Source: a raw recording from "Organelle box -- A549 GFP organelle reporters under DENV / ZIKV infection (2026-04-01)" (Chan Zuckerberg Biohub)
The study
Live A549 human lung adenocarcinoma cells, each well carrying one GFP-tagged organelle marker (SEC61B, TOMM20, EEA1 or CLTA), were imaged in 3D on a spinning-disk confocal, uninfected or after adding Dengue or Zika virus, with two replicate wells per condition.

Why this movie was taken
It is one of 17 CLTA fields from the Zika wells (D5, D6), here from D6; matching Dengue (D3, D4) and uninfected (D1, D2) fields allow comparison. It was not chosen for what it shows and may be uneventful. Left: GFP-CLTA, a marker for clathrin-coated vesicles, as a maximum projection that may not span the whole cell depth, reduced in size, gamma 0.7; the brightest parts can saturate. Right: label-free phase of the same field, one plane. Scale 0.352 µm per pixel. Four frames, at 0, 6, 12 and 18 h after the first; filming began a few hours after virus was added, exact delay and dose not given. No channel reports which cells are infected. Cells can move, divide or detach unseen between frames. Contrast is fixed; bleaching, drift and focus are uncorrected. Fields of one well may overlap and are not independent replicates.

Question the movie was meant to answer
What happens, if anything, to the clathrin marker and to the cells' number, shape and arrangement over 18 h in a well given Zika virus?

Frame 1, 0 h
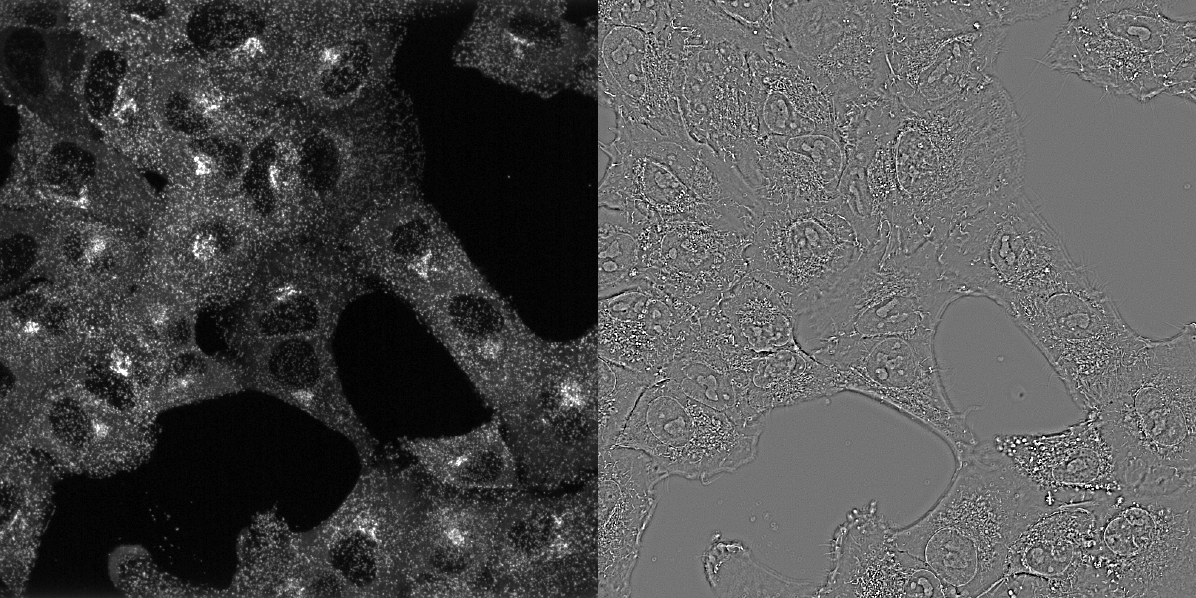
These A549 lung epithelial cells are running normal-looking clathrin traffic. Clathrin light chain A is part of the triskelions that assemble into coats, which pinch cargo from the plasma membrane and also form on the trans-Golgi network and endosomes before disassembling into a cytosolic pool. All three pools seem present: GFP-CLTA marks fine puncta throughout each cell, a dense cluster beside most nuclei, probably trans-Golgi and recycling endosomes, and a diffuse cytoplasmic haze. Nuclei exclude the haze, and the dots over them probably lie on membrane above or below, merged by projection.

Zika is known to enter many cells by clathrin-mediated endocytosis, then replicate on remodelled ER and leave through the secretory pathway. Filming starts hours after virus addition, so it probes later effects on trafficking and cell survival more than first entry.

The cells form a spread, subconfluent sheet with intact nuclei and nucleoli. Smooth, concave margins around the gaps suggest tension along the free edges, while ruffled borders elsewhere suggest active protrusion. One cell beside the central gap is packed with refractile granules and may be stressed, but nothing identifies it as infected. Marker brightness varies between neighbours, which may simply reflect expression or thickness.

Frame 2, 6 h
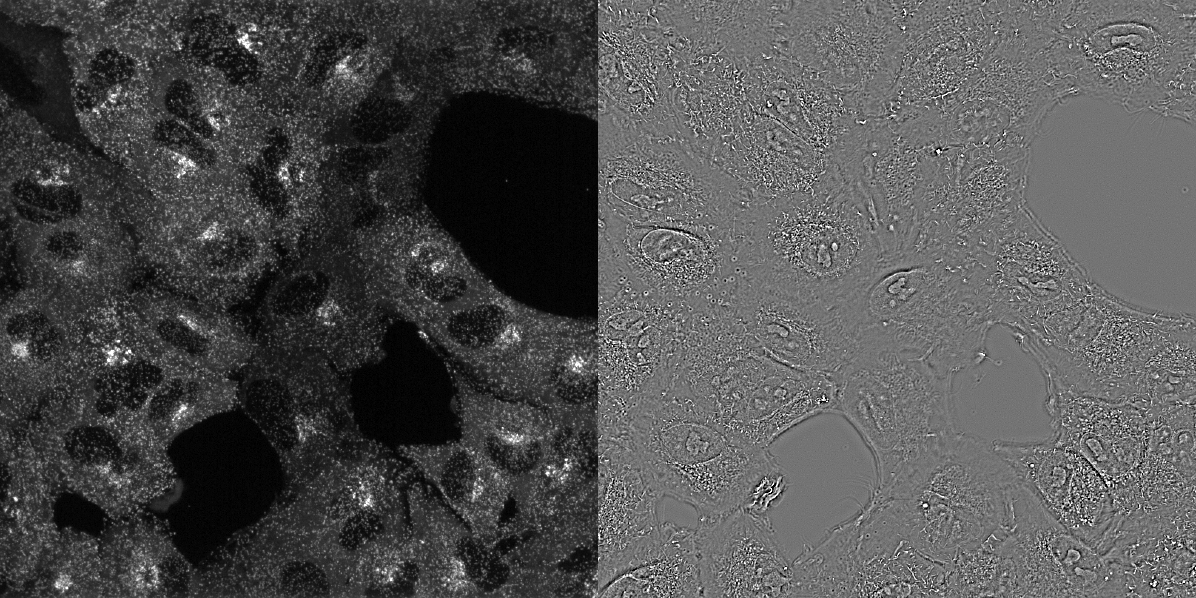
The A549 cells are closing the sheet's gaps: cell-free area falls from about 27% to 16% of the field, so over these 6 h spreading and migration outweigh any cell loss. The broad lower gap is now split into a smaller opening and a remnant, the central gap has narrowed from about 1,860 to 1,150 µm², and cells bridge the space that isolated the upper-right cell. Actin-driven protrusion probably advances these fronts, while the remaining smooth, concave edges still suggest tension. Several nuclei now lie in close, parallel pairs, as daughters do soon after division, so proliferation probably helps; six-hour sampling cannot exclude immigration, most obviously at the crowded lower right.

Clathrin traffic looks preserved: GFP-CLTA still marks dispersed puncta and juxtanuclear clusters, with no general collapse or dispersal. This argues against gross disruption but says nothing about uptake rate or infection.

At the lower gap's edge, a refractile, folded body carries diffuse GFP-CLTA without clear puncta. It is most likely a membrane ruffle, because at 0 h a cell reaching into this gap carried the same kind of folded, punctum-free fringe at its tip. Granular cells near the central gap remain attached, which weakens my earlier suggestion of stress, although the original cell cannot be followed with certainty.

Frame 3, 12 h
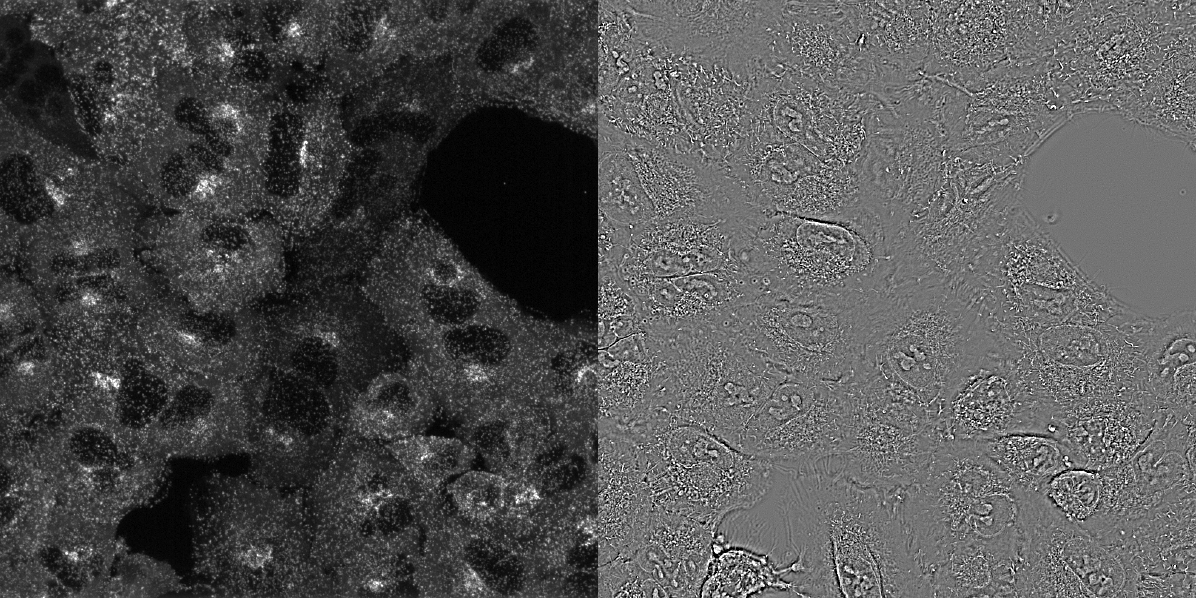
The A549 cells have finished closing the central gap: a continuous layer with GFP-CLTA puncta now covers it. The lower gap has shrunk by about half to an irregular slot as a broad, dim cell spread in from its right side. Crawling lamellipodia probably did most of this work. The large upper-right gap lost only about 8% of its visible area and keeps its smooth, concave rim, so closure is local; a taut actin cable or fewer protrusive cells there could explain the difference.

Division probably contributes too. On the left, where one compact cell with a sharp edge lay at 6 h, two flattened nuclei now mirror each other across a straight new border, each with its clathrin cluster on the far side, as expected of daughter cells.

Clathrin organisation persists, with puncta and juxtanuclear clusters in most cells, including those beside the closed gap. The low-CLTA cell at the upper left, which showed one large nucleus at 0 h, now contains several rounded areas that exclude GFP-CLTA. Nucleolus-like bodies lie in some of them, so they are more likely nuclear lobes or multiple nuclei than vacuoles.

Several cells at the lower right are compact and sharply outlined, as is a granular cell at the lower gap with thin processes. They could be recently divided, crowded, retracting or stressed, and without an infection marker none can be attributed to Zika. The folded body seen at 6 h is gone, as expected of a transient ruffle.

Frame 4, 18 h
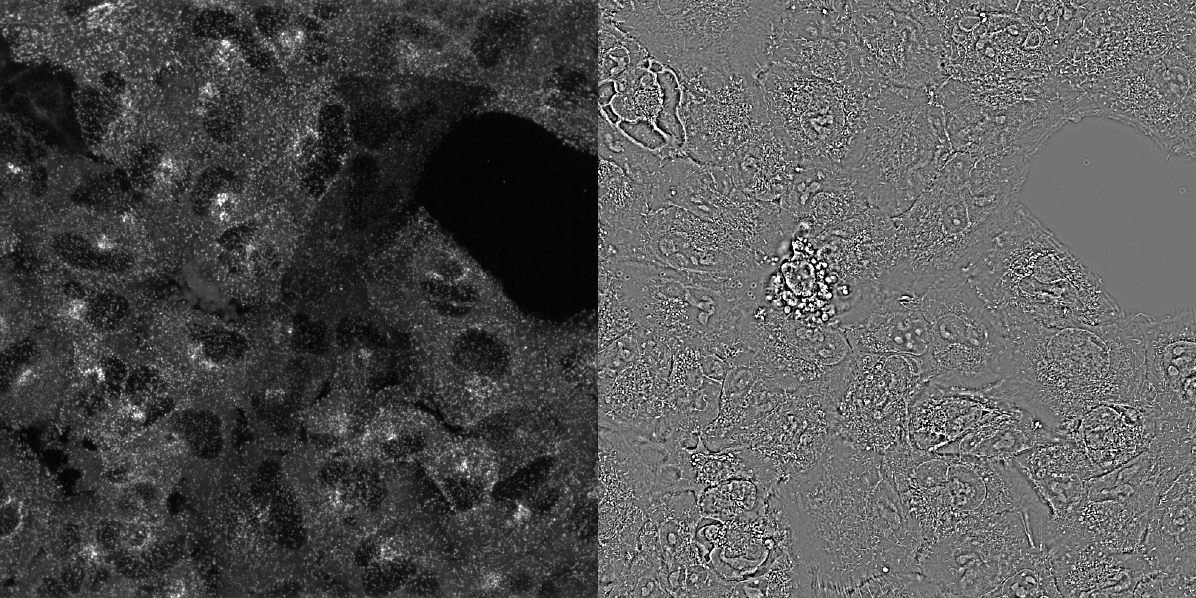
The A549 sheet has largely sealed its lower gap, leaving small slits between cells, so migration, spreading and probably division still outpace visible cell loss. The upper-right gap persists, with its rim little changed.

One cell has probably died near the middle of the left half. Phase shows a cluster of refractile, bleb-like bodies, and part of it carries a smooth GFP-CLTA haze without puncta, as expected if coats have disassembled or the protein sits in dying fragments. Apoptosis fits best, but six-hour sampling missed the onset. The rounded cell there at 12 h is not an obvious victim, because living cytoplasm with puncta, nuclear shadows and a juxtanuclear cluster still occupies its place beside the body. Another neighbour may have died, or debris settled there.

At the upper left, the low-CLTA cell now has thick, looping phase contours. Its outer outline is retained while compartments poorer in GFP-CLTA than its cytoplasm, though not as empty as the bare gap, surround a granular central body: large vacuoles or withdrawal of the cell body from its margin. Compact cells with ring-like contours also cluster where the lower gap was.

Zika can make ER-derived vacuoles and kill cells (PMC6971992), but A549 cells with intact RIG-I sensing largely resisted Zika-induced death for days at low dose (PMC7349056), so none of these events can be attributed to it here. Elsewhere, puncta and juxtanuclear clusters persist: over 18 h, clathrin organisation shows no field-wide disruption.

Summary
In A549 cells, clathrin triskelions assemble into coats that carry cargo from the plasma membrane, trans-Golgi and endosomes, then return to a cytosolic pool. At 0 h GFP-CLTA marked puncta, juxtanuclear clusters and haze in a spread sheet with gaps. Crawling and spreading cells, probably helped by division, then filled much of the open space, which fell from about 27% to 8% of the field. By 6 h they had divided the lower gap, narrowed the central one and enclosed the upper-right one. By 12 h the central gap was closed, and by 18 h only slits remained of the lower one. The upper-right gap lost only about 12% of its visible area after 6 h.

Some cells looked compact and sharply outlined at 12 and 18 h. At 18 h one probable dying cell appeared as refractile bodies with smooth, punctum-free GFP-CLTA, and a low-CLTA cell at the upper left showed thick looping contours. Most other cells kept puncta and juxtanuclear clusters, although the clusters stood out less than at 0 h.

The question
The movie answers this partly. Clathrin-marked structures persist and the cells increasingly cover the field. Nuclei rise from roughly 35 to 50 by eye; mirrored pairs, one replacing a single compact cell between 6 and 12 h, make division likely, though immigration may add. The 12 and 18 h frames add compact cells, and the 18 h frame one probable death and one abnormal cell.

Comparison with three uninfected fields argues that most of this is ordinary culture behaviour. Their coverage rose similarly, from 62-76% to 91-97%, against 73% to 92% here. The brightest clusters lost 14-20% of their contrast over the cytoplasm there and 22% here, with 12% and 24% in two other Zika fields, so the fading is shared and gives no clear Zika effect. Refractile, fragmented bodies are more frequent in another field of this well than in the uninfected fields, but few fields and wells were compared.

The movie cannot say whether Zika caused the death or the abnormal cell, because infected cells are unmarked. It also measures no uptake and has no frame from before virus addition.

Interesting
1. A low-CLTA cell at the upper left changes strongly. Its rounded GFP-poor areas at 12 h contain nucleolus-like bodies in places, so they are probably nuclear lobes or several nuclei, which cells in uninfected wells also have. The thick loops at 18 h enclose separate GFP-poor compartments, either large vacuoles, as Zika induces in other cells (PMC6971992), or spaces left as the cell body withdrew. Confidence is moderate for the nuclei and low for the loops. Test with frequent 3D imaging, DNA, membrane and fluid-phase dyes, then viral envelope or NS3 staining.

2. The upper-right gap stays open behind a smooth rim from 6 to 18 h while the others close. Greater size alone is a poor explanation: in two uninfected fields the largest gaps, similar or bigger at 6 h, shrank by 61-75% over the same time. In other epithelia crawling works at convex edges and purse-string closure at concave ones (PMC12527913), so a concave rim with little protrusion is a plausible guess; the gap also runs out of view. Test by imaging F-actin and myosin II, cutting the rim by laser and comparing gaps of matched curvature.

3. Juxtanuclear clusters lose contrast by 18 h with and without virus. Bleaching, focus, or cells thickening as they crowd could explain it; a real shift of clathrin off trans-Golgi or endosomal membranes is not excluded but needs no virus. Test with full-depth stacks, reduced exposure, a Golgi marker and per-cell infection staining.

